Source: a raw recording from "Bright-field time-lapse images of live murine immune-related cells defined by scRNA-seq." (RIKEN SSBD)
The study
Single live mouse cells were filmed in bright field, then isolated by an automated cell picker and profiled by single-cell RNA sequencing, which gave each cell its type. One set covers three cell lines (T cell, leukemia, hematopoietic progenitor); the other covers primary peripheral blood mononuclear cells (CD4+ T, CD8+ T and B cells).

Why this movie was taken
It is one recording of many in a collection linking live-cell images to sequencing-defined types, and was not chosen for any event. It shows one primary blood B cell. No treatment, stimulus or control is recorded; medium, temperature and substrate are unknown. Nikon Ti2-E inverted microscope, 20x objective, one focal plane, one greyscale panel without a marker: brightness is optical contrast and depends on focus. 30 frames, 1 min apart, 0 to 29 min. The field is a 32 x 32 µm crop, enlarged 4x (bicubic) to 400 x 400 px (0.08 µm per pixel as shown), so fine detail is limited. Contrast is fixed; no frames were dropped or averaged. The crop appears re-centred on the cell in each frame (inferred), so travel across the dish cannot be read. Any other cell in view is of unknown type.

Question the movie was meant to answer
What do the outline, size and internal bright-field texture of this B cell look like over 29 min, and do they change?

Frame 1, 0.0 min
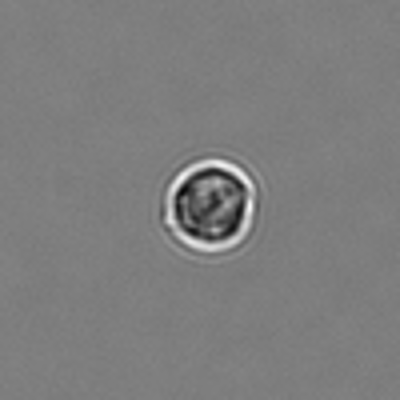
This B cell is in a rounded, resting-like state, about 6–7 µm across to the bright rim, a size usual for small, unactivated mouse lymphocytes. In such cells a large nucleus of mostly condensed chromatin fills most of the volume, leaving a thin shell of cytoplasm with a few mitochondria and vesicles. Beneath the membrane, an actin cortex pulled taut by myosin II keeps the cell round; local weakening or new actin assembly lets it bulge, ruffle or polarise. In the body, chemokines and integrin contacts drive that polarisation, while antigen binding to the B cell receptor triggers spreading and, over many hours, growth.

No stimulus is recorded here, so the movie asks how stable the outline, size and texture of one sequencing-typed cell are over half an hour.

The near-circular contour shows no leading edge or uropod, so the cell is not polarised now. It is not perfectly smooth: a tiny bump on one flank and a blunt corner nearly opposite could be small membrane protrusions, or an attached particle in the bump's case. The mottled interior probably combines chromatin clumps with overlying organelles, which unstained contrast cannot separate. The continuous, sharp boundary, without large blebs or fragmentation, gives no sign of death, though it does not prove viability.

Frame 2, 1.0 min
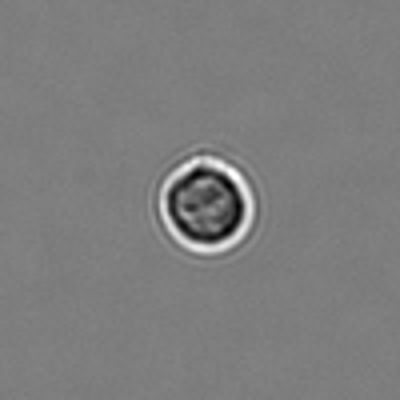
The B cell either remodels its surface or rolls within this minute, while staying rounded and unpolarised. The corner and bump on opposite flanks are gone, and a single blunt peak now stands elsewhere on the otherwise smooth contour. A local actin-driven protrusion, or outward pressure where the cortex is weaker, could raise such a peak in under a minute, and retraction could erase the earlier irregularities. A loosely attached cell could also turn and show another side. Simple in-plane rotation fits poorly: carrying the old corner to the new peak should bring the bump along, yet none appears at the expected place, and the internal dark patches do not turn to match. Tumbling out of the plane remains possible.

The interior pattern has changed too, probably through rolling, organelle movement or both. The broader dark border and slightly wider rim suggest a focus change, so they are not evidence of swelling or growth.

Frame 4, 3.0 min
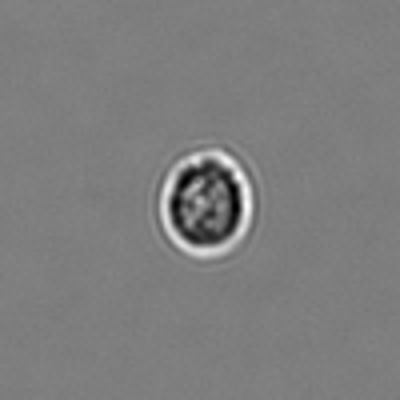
The B cell is probably remodelling its actin cortex, and its outline changes from one minute to the next. At 2 min it is again nearly round, but a narrow projection crosses its rim on one flank, well away from the earlier peak. By 3 min that projection is gone, and the cell is oval, about 15–20% longer than wide, with small notches and bumps at one end and a smooth opposite end.

Uneven actomyosin tension could elongate the cell, while local actin assembly could ruffle the irregular end. This is a first front–back asymmetry, but a single frame without a clear leading edge or uropod does not establish polarisation. Rolling alone now explains less: it could expose a hidden long axis or hide the projection, yet it must also account for the new ruffled end. The modest lengthening comes with slight narrowing, so it suggests reshaping more than growth. The altered interior probably reflects organelle or nuclear movement, rolling, or focus.

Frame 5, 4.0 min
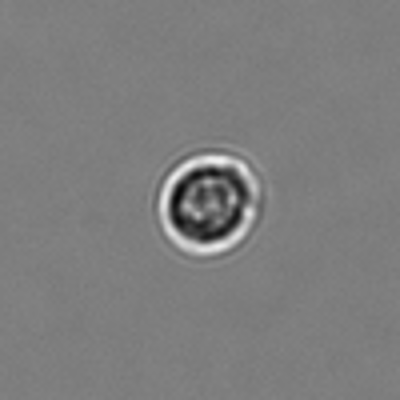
The B cell keeps one irregular end for a second minute, so its asymmetry is lasting longer than the earlier, short-lived bumps. That end has moved about 50° around the cell. At 3 min two notches flanked a shallow bulge; now a blunt shoulder and a small indentation with a bright spot flank a similar bulge, spaced about as far apart. The cell is also slightly rounder, its length now exceeding its width by only about 10%, and its long axis has swung the same way.

The simplest reading is that the cell turned while its cortex partly relaxed. Alternatively, a zone of actin assembly or weakened cortex may have travelled around the membrane. The interior does not clearly turn with the outline, which weakens pure in-plane rotation, although tilting or independent movement of the nucleus and organelles could hide a match.

The bulge could be an early protrusion, but without an obvious uropod opposite it, polarisation remains unproven. Cell size gives no sign of growth.

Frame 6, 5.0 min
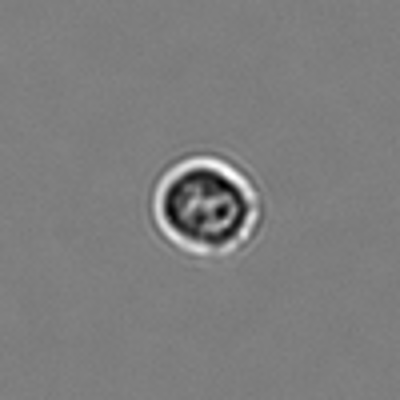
The B cell keeps its asymmetry for a third minute, and its irregular side becomes more extensive. Three interruptions now break the bright rim there, with short, nearly straight stretches of membrane between them, while the opposite side stays smooth. Patchy actin assembly could produce this, making small folds or ruffles where the cortex is uneven.

The earlier shoulder has flattened, and breaks appear farther round the cell. Another turn of about 50° would carry the shoulder and indentation onto two of the three breaks. Equally, the old indentation may have stayed near its place while remodelling spread to one side; the frames cannot decide.

Inside, a compact dark body about 1 µm wide, with a paler surround, now lies toward the irregular side. It may be a chromatin clump, vesicle or other organelle brought into focus by tilting, so it does not show that the cell's contents have polarised. With overall size steady and no clear uropod, persistent unevenness is better supported than growth or a migratory shape.

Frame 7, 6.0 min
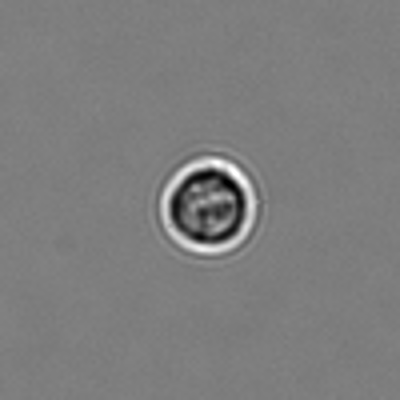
The B cell has returned to a nearly round shape within a minute, so the asymmetry followed since 3 min looks like a passing state rather than the start of stable polarisation. The three breaks on its irregular side have closed into a smooth arc. Cortical actomyosin tension probably pulled the membrane folds back in as the local actin supporting them disassembled.

Rolling is a weaker explanation here because the interior keeps much of its layout, with a pale diagonal band still lying above two dark patches. The compact dark body has become a broader, fainter patch, as a small tilt, organelle movement or focus change could produce. The stronger border suggests that focus did shift, which may hide some fine folds but would not easily round the outline.

A shallow dent remains, so the surface is not perfectly smooth. The cell has shortened by about 9% while its width is unchanged, which makes its outline about 8% smaller. A stretched or slightly flattened cell rounding up would do this, and there is no sign of growth.

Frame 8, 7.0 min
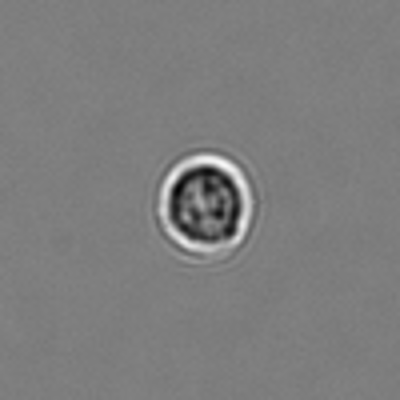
The B cell's surface becomes uneven again within a minute, so the rounding at 6 min now looks like a pause between episodes rather than the end of the asymmetry. One end stays smoothly curved, while the other gains a blunt corner, a neighbouring indentation where the rim fades, and a flattened stretch beyond it. Renewed local actin assembly beside a tense, contracted patch of cortex could produce this. A faint band outside the indented rim may be a thin membrane fold, although diffraction from the uneven edge could look similar.

The interior is rearranged too: the pale band runs more steeply and the dark patches have regrouped. A turn of about 90° in the plane would carry the old band and patches close to their new places, so the cell, or the nucleus inside it, may have spun almost on the spot. The match is only just better than chance, so tilting or independent organelle movement remains possible. Two tiny marks on opposite flanks belong to the imaging background and cannot argue against a turn.

The cell is about 8% longer than wide, through equal slight lengthening and narrowing. With no clear uropod, neither growth nor stable polarisation is supported.

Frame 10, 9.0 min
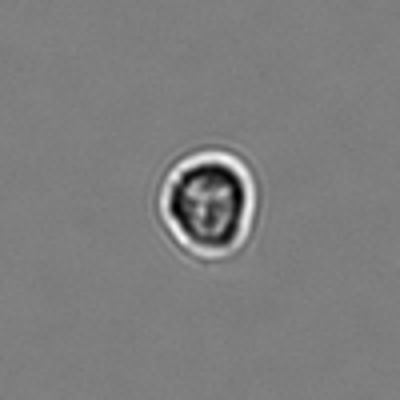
The B cell now takes its clearest front–back asymmetric shape so far, a pear with one broad, rounded end and one tapered end. It got there in two steps. At 8 min the cell lengthened and the rim broke open beside a bump at the previously irregular end, with a faint haze outside that may be a thin, out-of-focus membrane fold. By 9 min that gap had closed into a smooth, nearly straight side, the opposite flank had turned slightly hollow, and a small notch had appeared on a shoulder of the broad end. Uneven actomyosin contraction along the flanks could squeeze the cell into this taper, though a tilt exposing a longer profile would look similar.

The cell went from about 8% to 14% longer than wide by 8 min, without narrowing, and kept that elongation while the taper formed. Its outline is about 9% larger than at 7 min, which more likely reflects flattening, tilt or focus than growth within two minutes. The interior has regrouped, perhaps as the nucleus turned or deformed. The taper could be an early uropod, but one frame cannot establish polarity.

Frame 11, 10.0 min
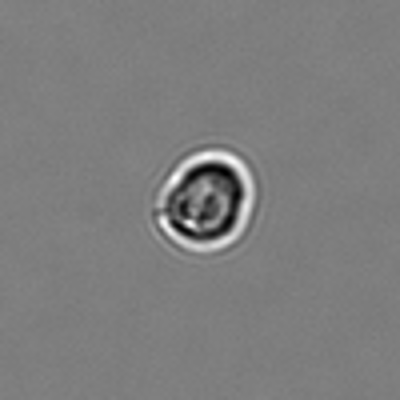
The B cell loses its tapered end within a minute, which weakens the idea of an early uropod. The narrow end has drawn in and become a broad, smooth curve, while the neighbouring flank has pushed out into a blunt corner. The cortex there has probably yielded or gained new actin as tension eased at the former tip. The cell remains about 16% longer than wide, but its long axis has swung about 40° toward that corner.

At the corner, a narrow dark line crosses the rim, much like the short-lived projection at 2 min. It could be a thin protrusion, a sharp membrane fold or a small attached particle.

Simple in-plane rotation again fits poorly: the bright spot on the opposite end's shoulder and the flattened far flank stay nearly in place while the taper disappears. Tilting is still possible, since the interior has regrouped into two dark patches with a small bright spot near the border, perhaps a vesicle or a focus effect. Length hardly changes while the cell narrows by about 3%, so this is reshaping, not growth.

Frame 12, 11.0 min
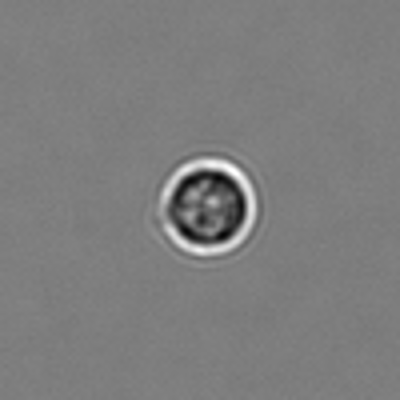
The B cell rounds up again within a minute, losing the elongation, flattened flanks and opposite shoulder seen at 10 min. With its length and width now nearly equal, it repeats the recovery at 6 min, so it appears to alternate between deformed and round states rather than progress toward stable polarity. Probably the uneven contraction relaxed, letting cortical tension act evenly and draw the membrane into folds too fine to resolve here.

The former corner is not fully erased: a shallow point with a dimmed rim remains where the dark line crossed, as expected if a protrusion or fold there is withdrawing. An attached particle shifting out of focus could look similar. This retained position weakens simple in-plane rotation.

The cell has shortened by about 7% and widened by about 6%, so its projected area hardly changes. That is what a deformed cell does when its cortex evens out, whereas an elongated cell tipping end-on should shorten without widening. The interior now shows a central bright spot and scattered pale patches, probably from nuclear or organelle movement, tilt or focus.

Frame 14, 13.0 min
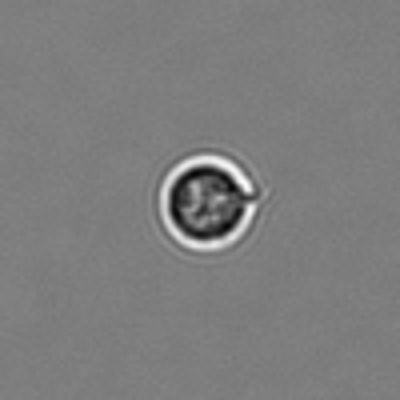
The B cell moves its surface activity to the opposite flank and ends with a narrow projection there, while the rest of the body stays round. By 12 min the shallow point left from 11 min has smoothed away, and the opposite side has flattened between two blunt corners. By 13 min the corners are gone, and a slender dark process, roughly 1 µm long, crosses the rim within that formerly flat stretch.

The nearly straight membrane on either side of its base suggests the surface is being drawn into a point. Bundled actin could push it out, or a small adhesion could hold a membrane tether as the cell shifts. Similar features at 2 and 10 min make a recurring protrusion plausible, although one lasting structure or attached particle could roll in and out of view. A half-turn in the plane is poorly supported, because no matching point appears at 12 min.

The interior pattern has changed again, but body size is nearly steady, and a lone spike does not establish polarity or a uropod.

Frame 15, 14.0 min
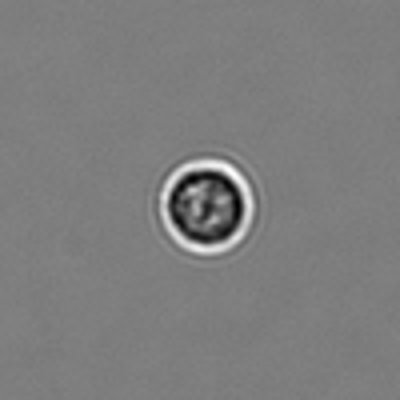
The B cell loses its narrow projection within a minute and becomes nearly circular, its third return to roundness after those at 6 and 11 min. The rim has closed where the process crossed it, and the straight membrane on either side of its base has mostly become curved again. If the process was an actin-supported spike, its filaments probably disassembled and cortical tension drew the membrane back. If it was a tether, it may have detached and recoiled.

A large roll is less likely this time, because the interior keeps a similar layout: a pale band on one side, a dark patch near the centre and a bright patch toward the former spike. A small tilt or focus change could still hide a thin process or attached particle, and could explain the altered detail within those patches.

Only a faint corner remains beside the former spike. Body size is steady, so the frames support a brief surface deformation, without growth or lasting polarity.

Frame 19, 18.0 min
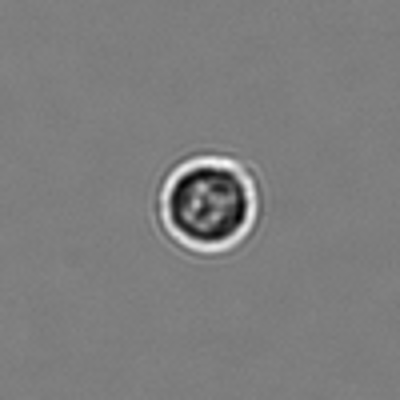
The B cell extends its longest process so far and loses it within a minute, while its body stays nearly round. At 15 min a thin process projects about 2 µm beyond the rim, with a dark line marking its base. The interior keeps its layout as the process appears, so a large roll did not carry it into view; it probably formed there, or tilted into focus. Its slender form favours an actin-supported protrusion or membrane tether over the compact attached particle considered earlier, though an attached strand is possible. By 16 min it is gone, through retraction, detachment or movement out of focus. Lymphocyte microvilli range from 0.1 µm to several micrometres long and mostly vanish within a minute when actin is depolymerised (PMC7516127), so such a lifetime suits an actin spike.

Fainter surface activity follows: a hazy edge lies outside one flank at 17 min, and by 18 min a notch with a similar haze sits about a third of the way round the cell. These may be shallow, out-of-focus folds. The interior keeps much of its layout between those two frames, so in-plane rotation explains this shift poorly, and local remodelling fits better.

A compact dark body near the new notch strengthens from a fainter patch, perhaps by tilt or focus. Body size is nearly steady, and the shifting sites suggest no stable polarity.

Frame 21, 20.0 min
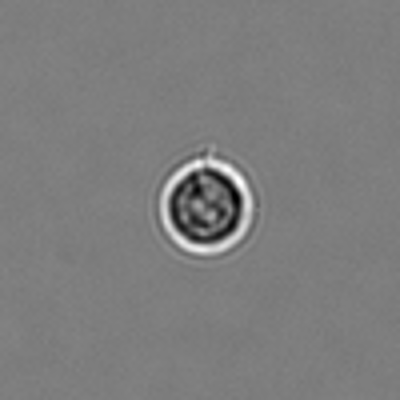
The B cell again puts out a narrow process, about 1 µm beyond the rim, which stands at two widely separated places a minute apart. At 19 min it sits roughly 80° round from the 18 min notch, with a bright base, and the rim between the two sites is dimmed and uneven. By 20 min that flank has closed smoothly, and a process stands about 120° back the other way, with a dark seam across its base.

New actin-supported protrusions could form and retract this fast. However, a compact dark body lies near the surface feature in all three frames, so one lasting process or tether carried by a turning cell is also possible. The rest of the interior does not turn to match either jump, which argues against simple in-plane rotation but leaves tumbling or independent organelle movement open. Alternatively, the process's base could itself produce the dark contrast.

The body is only about 4% longer along the process axis, as if drawn slightly toward it, without clear growth or stable polarity.

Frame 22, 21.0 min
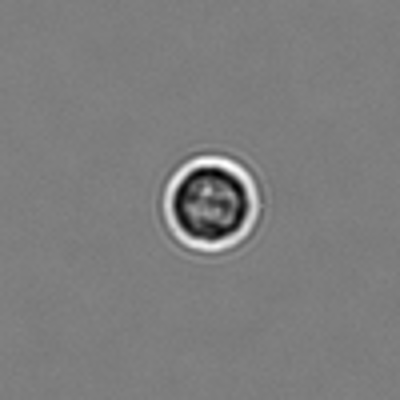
The B cell loses its narrow process within a minute and becomes almost circular again, so this projection too is short-lived in view. The rim has closed smoothly where the process stood, and the slight elongation along its axis has gone, as expected if an actin-supported spike was withdrawn or a tether released and cortical tension evened out.

The compact dark body beside the process is gone as well. Their joint loss fits either one structure tipping out of focus or a base that itself made the dark contrast. The interior has regrouped into two dark patches below a bright spot, so the cell may have turned or tumbled, although no simple in-plane turn reproduces the new layout.

Nearly opposite the former process, the cell now shows a shallow bulge beside a slight dent, with a dark area just inside. This may be a new site of cortical unevenness, or a tilted view of an existing one. The thicker dark border suggests a focus shift, and body size gives no sign of growth.

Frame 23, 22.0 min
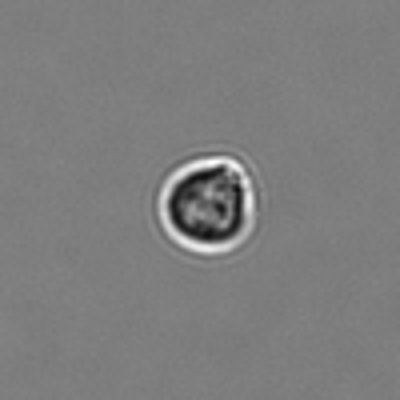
The B cell pushes out a blunt corner on one shoulder within a minute and changes from nearly circular to a teardrop, about 5% longer toward the corner than across. The dark border breaks up at the tip into a paler, finely speckled zone, while the two sides leading to it flatten. Local actin assembly could be pushing out a thin, ruffled lobe there, or uneven contraction could be driving cytoplasm through a weaker stretch of cortex.

Local deformation fits better than a large roll this time. Away from the corner the interior keeps its layout more closely than in any other minute so far, turning by no more than about 10°, with a central bright spot, dark patches either side of it and a dark area at the opposite border. A small tilt could still accentuate the point.

The bulge and dent seen at 21 min have smoothed away, so activity did not build there. The tip resembles an early front or tail, but one frame cannot establish polarity. The outline is about 7% larger, gaining in length and width alike, which suggests some flattening or a focus change more than growth.

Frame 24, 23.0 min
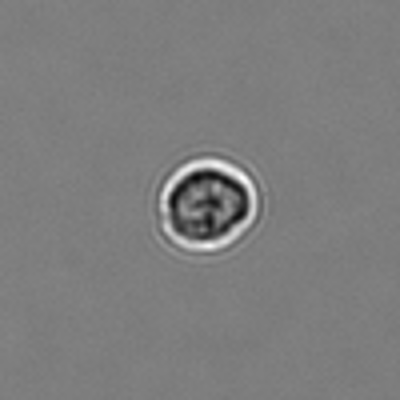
The B cell withdraws its teardrop tip within a minute but becomes more elongated, so the 22 min point gave way to a new deformation rather than a stable front or tail. The speckled tip has closed into a smooth, flattened side. Next to it the cell now bulges broadly, and beyond the bulge the flank is slightly hollow. Cortical tension probably drew the tip in while neighbouring cortex yielded and a stretch of flank contracted.

At the end opposite the new bulge, the rim dims at two small nicks and the dark border becomes paler, perhaps over shallow folds. A turn of about 45° could carry the tip to the new bulge, but the speckling did not travel with it and the dark area at the opposite border has not turned to match. Tumbling remains possible, because the interior has regrouped into a central dark arc above a separate dark patch.

The cell is now about 13% longer than wide, mainly because it has narrowed by about 8% while lengthening slightly along the axis through the bulge. Its outline shrinks by about 6%, so squeezing of the flanks or tilt explains this better than growth.

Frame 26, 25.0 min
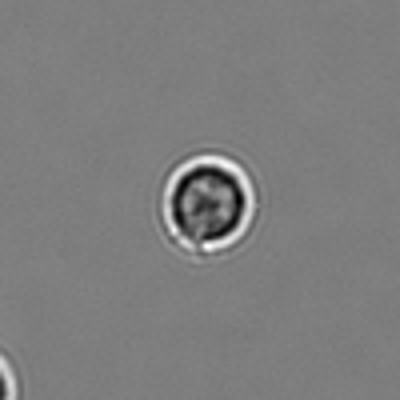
The B cell rounds up by 24 min, then by 25 min reopens its surface elsewhere, repeating the cycle of recovery and brief local deformation. At 24 min the bulge and hollow flank are gone. The interior still has a dark band above a separate dark patch, so the cortex probably relaxed without a large roll. One small notch remains, about 40° from the two nicks seen at 23 min.

By 25 min that notch has closed, and two breaks cross the rim roughly 70–100° farther round. A faint wisp lies outside one, and the dark border fades between them. Patchy actin assembly could be raising folds or a short protrusion there. A roll carrying older features is also possible, since the interior has regrouped into one central dark patch.

The cell is only 5–8% longer toward the breaks, without clear growth. A second cell of unknown type is now partly in view, some 17 µm away and well short of contact. The B cell shifts by less than 0.5 µm against the fixed background in that minute, so it is mainly the neighbour that has moved.

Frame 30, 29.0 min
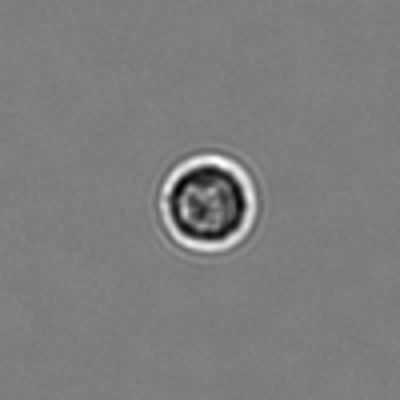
The B cell ends the movie close to round, after one more cycle of closing, opening and smoothing its surface. Both breaks are gone by 26 min, but at 27 min the rim gapes again about 20° from one of them, with the body stretched to about 10% longer than wide. The interior keeps much of its layout as the gap opens, so local cortical weakening or protrusion fits this step better than a large roll. By 28 min the gap has closed into a faintly angular outline, while a compact dark body and a larger dark patch stay recognisable inside.

At 29 min a dimmed stretch of rim lies about 35° round from the 27 min gap. Between 28 and 29 min the interior pattern turns about 30° the same way, so one weak or actin-rich patch may have been carried round by a small turn of the cell, fading and reappearing on the way.

Over 29 min, the cell repeatedly deforms within a minute or so and recovers, its interior pattern shifts, and its size stays nearly steady. This suggests a mechanically active cortex without growth, sustained polarity or signs of death. The neighbouring cell has left view without visible contact.

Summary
This B cell probably balances an actomyosin cortex that holds it round against local actin assembly or cortical weakening that lets the membrane bulge, fold or extend. It began nearly round with small irregularities, became oval at 3 min and kept an uneven side until 5 min. It rounded at 6 min, lengthened by 8 min, tapered to a pear at 9 min and recovered by 11 min. Narrow processes crossed the rim at 2, 13, 15, 19 and 20 min, and possibly at 10 min; the 15 min process reached about 2 µm beyond the body. Rounding at 14 and 21 min was followed by a brief teardrop at 22 min, a squeezed shape about 13% longer than wide at 23 min, and openings in the rim at 25 and 27 min. The cell was almost round again at 29 min.

Its interior pattern changed repeatedly, probably through nuclear or organelle movement, turning and focus, yet in about a third of the minutes the layout held or turned only slightly. Against the fixed background the cell shifted about 4 µm in the first 6 min, at up to 2 µm per minute, and stayed within about 2 µm after 14 min. Surface activity never settled into a lasting front and uropod. The cortex itself was not labelled, so this mechanism remains an inference.

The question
The movie answers this partly. It is clear for outline: the B cell is mostly round but deforms and recovers within one to a few minutes (round at 6, 11, 14, 21 and 29 min; more than 10% longer than wide at 3–5, 8–10, 23 and 27 min). Size is nearly steady, with a mean diameter of 6.6–7.2 µm to the bright rim; the larger outlines mostly go with deformed shapes. The rim is slightly larger at 29 than at 0 min, but most of that difference is already present at 6 min, alongside a broader dark border, so focus or flattening explains it better than growth. Texture changes clearly between 0, 6, 11, 21 and 29 min, but one unlabelled focal plane cannot separate nuclear change from rolling or focus.

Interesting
1. Surface deformation returns after each rounding. This could mean unstable cortical tension in an unpolarised cell. I am fairly sure of reshaping, since the interior layout holds while the surface changes at 15, 22 and 27 min, but not of its cause. Another B cell from the same plate also stays round with brief spikes and hazy edges, whereas a CD8+ T cell from that plate repeatedly stretches to about twice its width, so the behaviour here is not peculiar to this cell and falls well short of a migratory shape. Faster three-dimensional imaging of membrane and F-actin, with myosin II or Arp2/3 inhibition, would test the cause.

2. The narrow processes could be actin spikes probing the surroundings, adhesion tethers or attached strands. I am fairly sure of the process at 15 min, but unsure of its identity. Its length and brief appearance fit the dynamic, actin-supported microvilli of lymphocytes (PMC7516127). Membrane and actin labels, on adhesive versus non-adhesive surfaces, would distinguish these.

3. The interior regroups between minutes, perhaps because the nucleus turns independently of the cortex. A turn of about 30° is fairly clear between 28 and 29 min, and one near 90° is possible between 6 and 7 min. My confidence in independent nuclear turning is low, since tumbling or focus could do the same. Labelled chromatin and membrane, followed through focal stacks, would decide.

